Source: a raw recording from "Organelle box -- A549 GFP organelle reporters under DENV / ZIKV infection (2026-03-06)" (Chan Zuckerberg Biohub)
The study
Live A549 human lung adenocarcinoma cells, each well carrying one GFP-tagged organelle marker (MAP4, TOMM70, VPS35, ATG101, ATP1B3 or PEX3), were imaged in 3D every 6 h under four conditions: two uninfected wells, one Dengue-infected and one Zika-infected.

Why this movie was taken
It is one field of the collection, not chosen for what it shows: VPS35 marker, Zika-infected well D3. This marker has 9 Zika, 9 Dengue and 17 uninfected fields, with the same layout and fixed contrast. Left: GFP-VPS35 (retromer / endosomes), a spinning-disk maximum projection that may not span the cells' whole depth; gamma 0.7, reduced in size, brightest parts can saturate. Right: label-free phase reconstructed from brightfield, one plane. Scale 0.353 µm per pixel. Only four frames: 0, 6, 12 and 18 h after the first. Filming began a few hours after virus was added; exact delay and dose are not given. No channel reports which cells are infected. Cells can move, divide or detach unseen between frames. Bleaching, drift and focus are uncorrected. Fields of one well may overlap and are not independent replicates.

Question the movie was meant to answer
Do the VPS35 signal, or the shape, number and arrangement of the cells, change over 18 h in a Zika-exposed well, and how does this compare with uninfected and Dengue fields?

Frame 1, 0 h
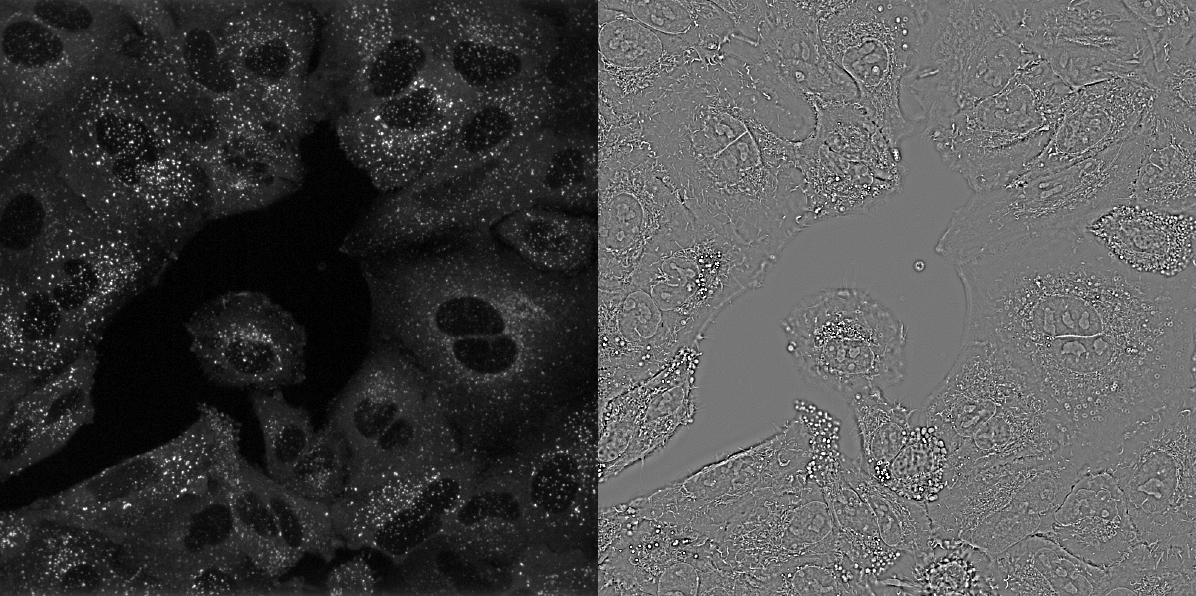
These A549 lung epithelial cells use retromer, built around VPS35, to rescue receptors and transporters from endosomes before they reach lysosomes, returning them to the Golgi or plasma membrane. VPS35 shuttles between cytosol and endosome membrane, which fits the pattern here: bright puncta, many gathered beside the nuclei, over a weaker cytoplasmic haze, with nuclei largely excluding the protein. Puncta over nuclei probably lie above or below them in the projection.

From other work, Zika enters by endocytosis, fuses from acidified endosomes and replicates on remodelled ER. Filming began hours after exposure, so much of the first entry has probably passed; the series asks whether later infection alters endosomes or the cell sheet. This is not a pre-infection baseline, and nothing identifies infected cells.

For now the cells look mostly well spread and attached, forming a sheet around a cell-free gap that holds one cell with a broad, thin margin. VPS35 already varies: some cells carry dense, bright puncta, while a large cell bordering the gap has finer, dimmer ones. That cell has two closely apposed nuclei, suggesting failed cytokinesis, common enough in this cancer line. A few cells are packed with refractile granules, possibly lipid droplets, lamellar bodies or vacuoles, which alone do not indicate infection.

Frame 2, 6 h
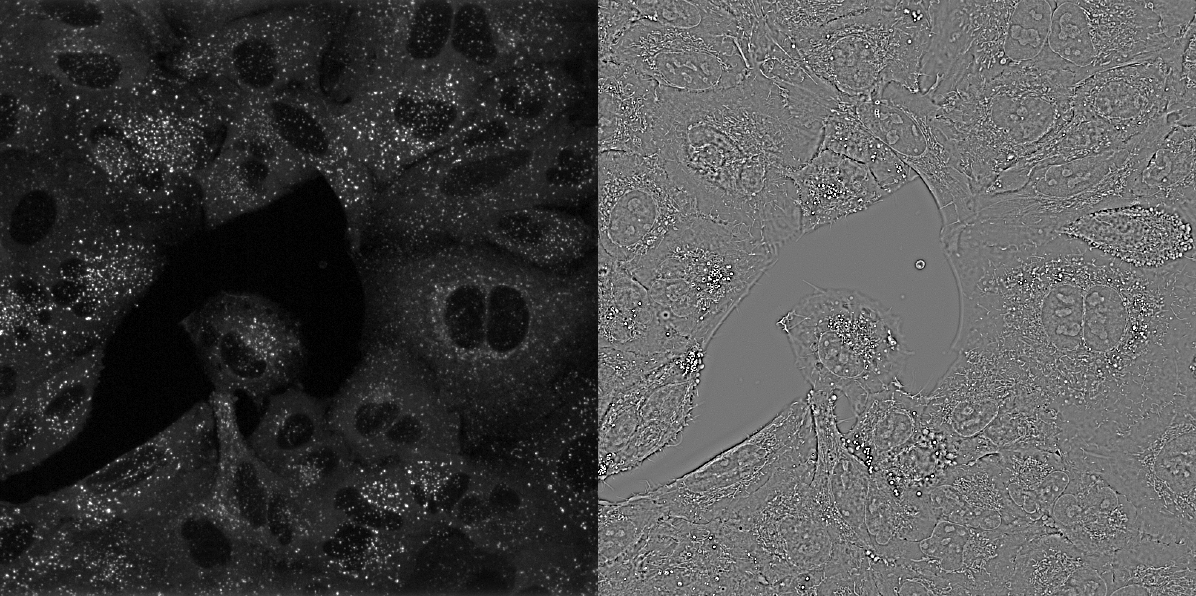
The cells are closing the gap from its upper end: epithelial cells from both sides have met across the notch that separated them at 0 h, and one with an elongated nucleus now lies there. The open area has fallen from about 5,400 to 4,400 µm². A small particle stuck in the gap has moved only about 1 µm, so this is cell migration, not stage drift. The margins now run in smooth arcs, probably drawn taut by contractile actin at the free edge. The lone cell still occupies the gap, close against the cells below. A second, small pocket at the sheet's lower edge has also closed, and the thick, granular cell that sat in it is no longer recognisable; it may have spread again or moved away.

VPS35 stays punctate, with no field-wide loss or swelling of endosomes. In the lone cell, the puncta that capped the gap-facing side of the nucleus have swung round to its flank, together with refractile granules, as expected if endosomes follow a repositioned microtubule-organising centre. The large binucleate cell's paired nuclei have turned about a quarter circle, and refractile granules now ring them more densely. Cells remain spread, without widespread rounding or detachment; ordinary motility explains these changes, so none can be assigned to Zika.

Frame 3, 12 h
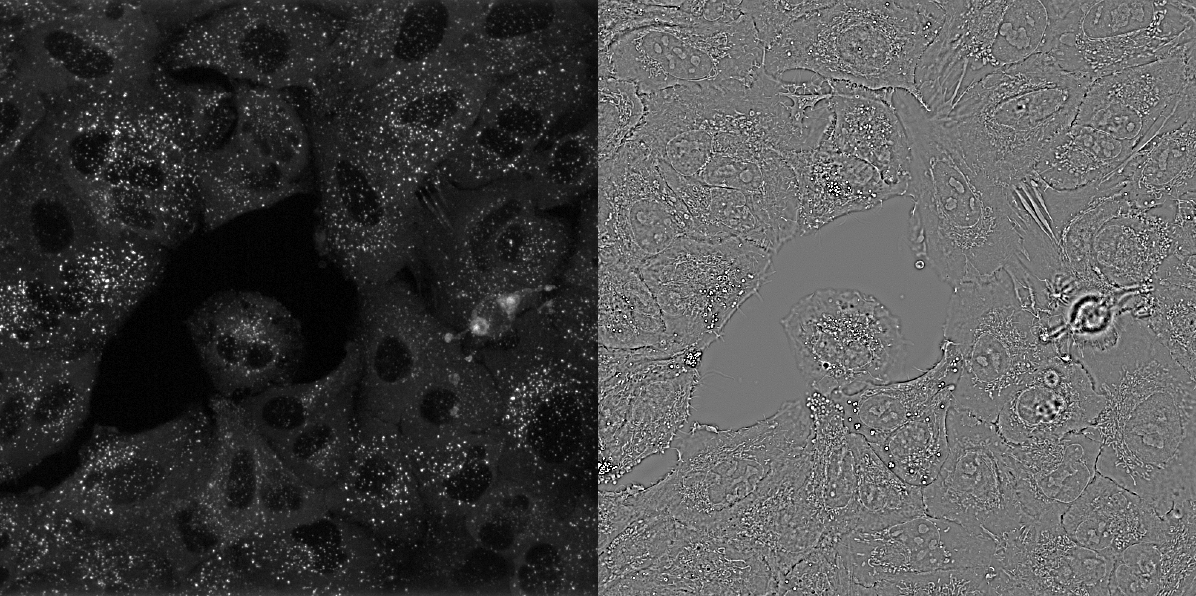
The large binucleate cell has disappeared as a recognisable unit, and a shrunken, strongly refractile cell with thin processes and terminal blobs now lies within its former territory. Its VPS35 is concentrated into bright, diffuse masses, as expected when cytoplasm collapses into a smaller, thicker volume; this need not mean more retromer. It is probably dying, perhaps by apoptosis, but whether it was the binucleate cell is unclear. Two nuclei in similarly dim, finely punctate cytoplasm now lie in the lower part of this ground. The simplest source is the smaller binucleate cell that lay just below at 6 h and is not otherwise accounted for; daughters of the large cell remain possible. Nearby, a big crescent-shaped nuclear profile curves round a granule-bearing cell, as when one cell lies over or inside another, and may belong to the displaced binucleate cell. A cell with a large nucleus and dense puncta has moved into another part of the ground, and parallel strands suggest retracting or stretched cell edges.

The sheet keeps closing the gap, now about 3,400 µm²: cells pinch its lower tail, and the upper right margin reaches the stationary particle. The lone cell is rounder but attached. Near the sheet's lower edge, a cell with two nuclear lobes at 6 h now has one full-sized nucleus and a smaller VPS35-poor body. Elsewhere VPS35 remains punctate, without widespread swelling or loss. One dying cell cannot be attributed to Zika: in other work, apoptosis at 24 h was undetectable in A549 cells given an epidemic strain, and reached about a tenth of infected cells with an African strain [PMC6912272].

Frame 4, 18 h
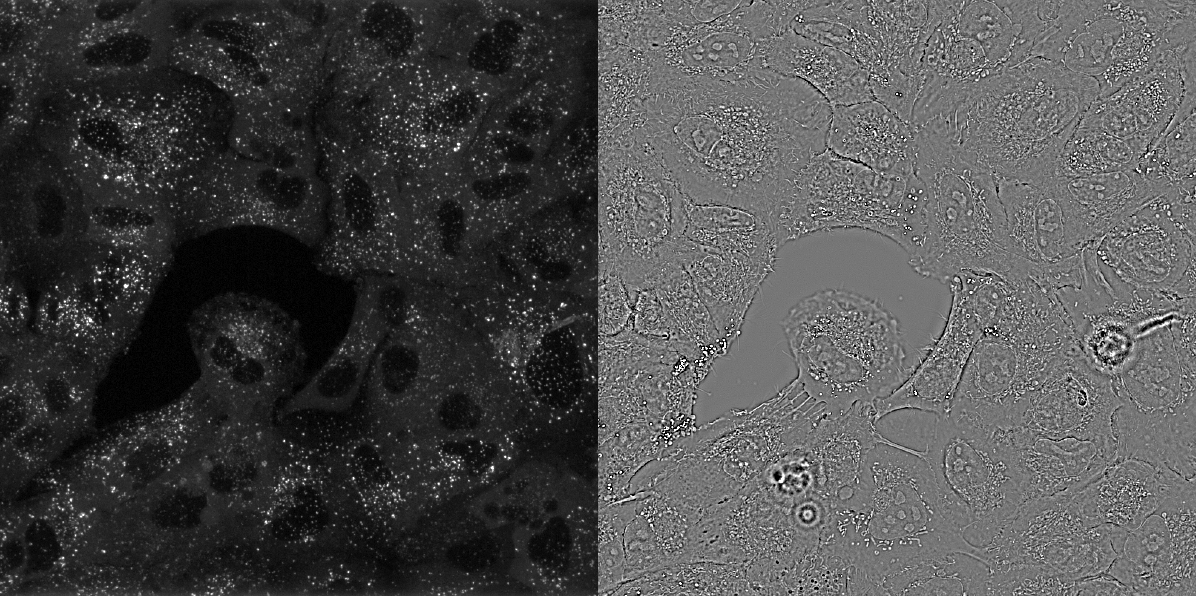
The sheet keeps advancing into the gap, which has shrunk to about 2,400 µm² but is still open: the upper margin has moved down into a smooth arc, cells cover the spot where the stuck particle lay, the lower tail has almost closed, and a slender cell with a taut, concave edge now borders the gap beside the lone cell. The lone cell has gained a broad attachment to the cells below, with fine strands at its base that are probably retraction fibres or adhesive processes. Its VPS35 puncta remain clustered on the gap-facing side, and two nuclear profiles adjoin, as at 12 h, so it is binucleate or has a lobed nucleus.

The shrunken cell is still refractile, but its diffuse VPS35 has faded to about a third or less of its 12 h brightness, supporting death with protein leakage, unless it has risen out of focus. New refractile bodies lie over lower cells, perhaps debris. Near the sheet's lower edge, what appears to be the cell that had a full-sized nucleus and a smaller body at 12 h now shows no large nucleus, only about seven round VPS35-poor bodies some 3–5 µm across, amid faint puncta and a fairly bright haze. Nuclear fragments, perhaps re-formed after a faulty mitosis, fit this sequence better than vacuoles, although no DNA label tests it. Elsewhere VPS35 stays punctate, at the same density over the cells as at 0 h (about 62 puncta per 1,000 µm²), so no sheet-wide Zika effect is evident.

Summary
A549 cells use retromer, containing VPS35, to retrieve receptors and transporters from endosomes before lysosomal degradation. At 0 h, VPS35 marks endosomal puncta, often clustered near nuclei, over a cytosolic haze; brightness and density vary between cells. The cells form a spread sheet around a gap holding one isolated cell. By 6 h, cells have met across its upper notch, and the large binucleate cell's paired nuclei have turned about a quarter circle. By 12 h, that cell is no longer recognisable: a shrunken, refractile cell with diffuse, concentrated VPS35 lies in its former territory, and two nuclei in similarly dim cytoplasm, perhaps those of a smaller binucleate neighbour, lie nearby. By 18 h, the sheet has advanced further, the gap's tail has almost closed, and the formerly isolated cell is broadly joined to cells below. The shrunken cell has lost most of its diffuse VPS35 signal, consistent with death and leakage, and a cell near the lower edge appears to have gone from one main nucleus to many small nuclear-like bodies. Endosomes elsewhere remain punctate, so retromer's membrane association persists.

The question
This movie answers the question partly. VPS35 does not change across the sheet: puncta density over cells stays at 61–64 per 1,000 µm² in all four frames and mean punctum size is steady, in a measurement that detects a planted loss of a quarter of the puncta or their swelling. It cannot exclude effects in a few cells, since infected cells are unidentified. Cell arrangement does change: the gap shrinks from about 5,400 to 2,400 µm², neighbours rearrange, and one cell appears to die at 12–18 h. Most cells stay spread. Cell number cannot be judged reliably because cells enter, leave and may divide unseen.

The fields compared do not show a Zika-specific difference. In two uninfected fields, one per well, gaps also shrank, from about 13,900 to 4,100 and 11,700 to 4,200 µm², and VPS35 stayed punctate (42–63 per 1,000 µm², rising slightly). A second Zika field (53–58) and a Dengue field (56–61) closed their gaps; another Dengue field stayed punctate to 12 h, but its last frame is out of focus. Density differs as much between fields as between conditions. Shrunken refractile cells or debris appear in the other Zika and both Dengue fields, and less clearly in the two uninfected ones, but this is too few fields to compare death rates. In other work, an epidemic Zika strain caused no detectable apoptosis in A549 cells at 24 h [PMC6912272], so little cell loss within this window is not surprising.

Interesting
1. The large binucleate cell's fate between 6 and 12 h is open. It may have become the shrunken cell, or moved aside, where a big crescent-shaped nucleus now curves round a granule-bearing cell, or divided. The two dim nuclei nearby need not be its daughters, because a smaller binucleate neighbour with equally dim puncta is unaccounted for. Confidence in any one is low. Imaging every 10 minutes with a DNA marker would decide.

2. At 12 h, a cell near the shrunken one bears dark, refractile bodies over its nucleus and a diffuse VPS35 patch; a curved dense body remains at about that place at 18 h. It could be clearing fragments of a corpse, degenerating, or merely lying beneath debris. Confidence is low. Three-dimensional membrane imaging, a pH-sensitive corpse label and caspase staining would separate these.

3. A cell at 18 h has about seven small, round VPS35-poor bodies and no large nucleus. Zika can induce vacuoles from ER [PMC6971992], but what appears to be the same cell had two nuclear lobes at 6 h and a main nucleus plus a small body at 12 h, which favours nuclear fragmentation, perhaps after faulty mitosis. An uninfected field also holds a cell with several separate nuclei, so multinucleation needs no virus. Confidence is moderate. DNA and ER markers with Zika antigen staining, counted in control wells too, would test it.

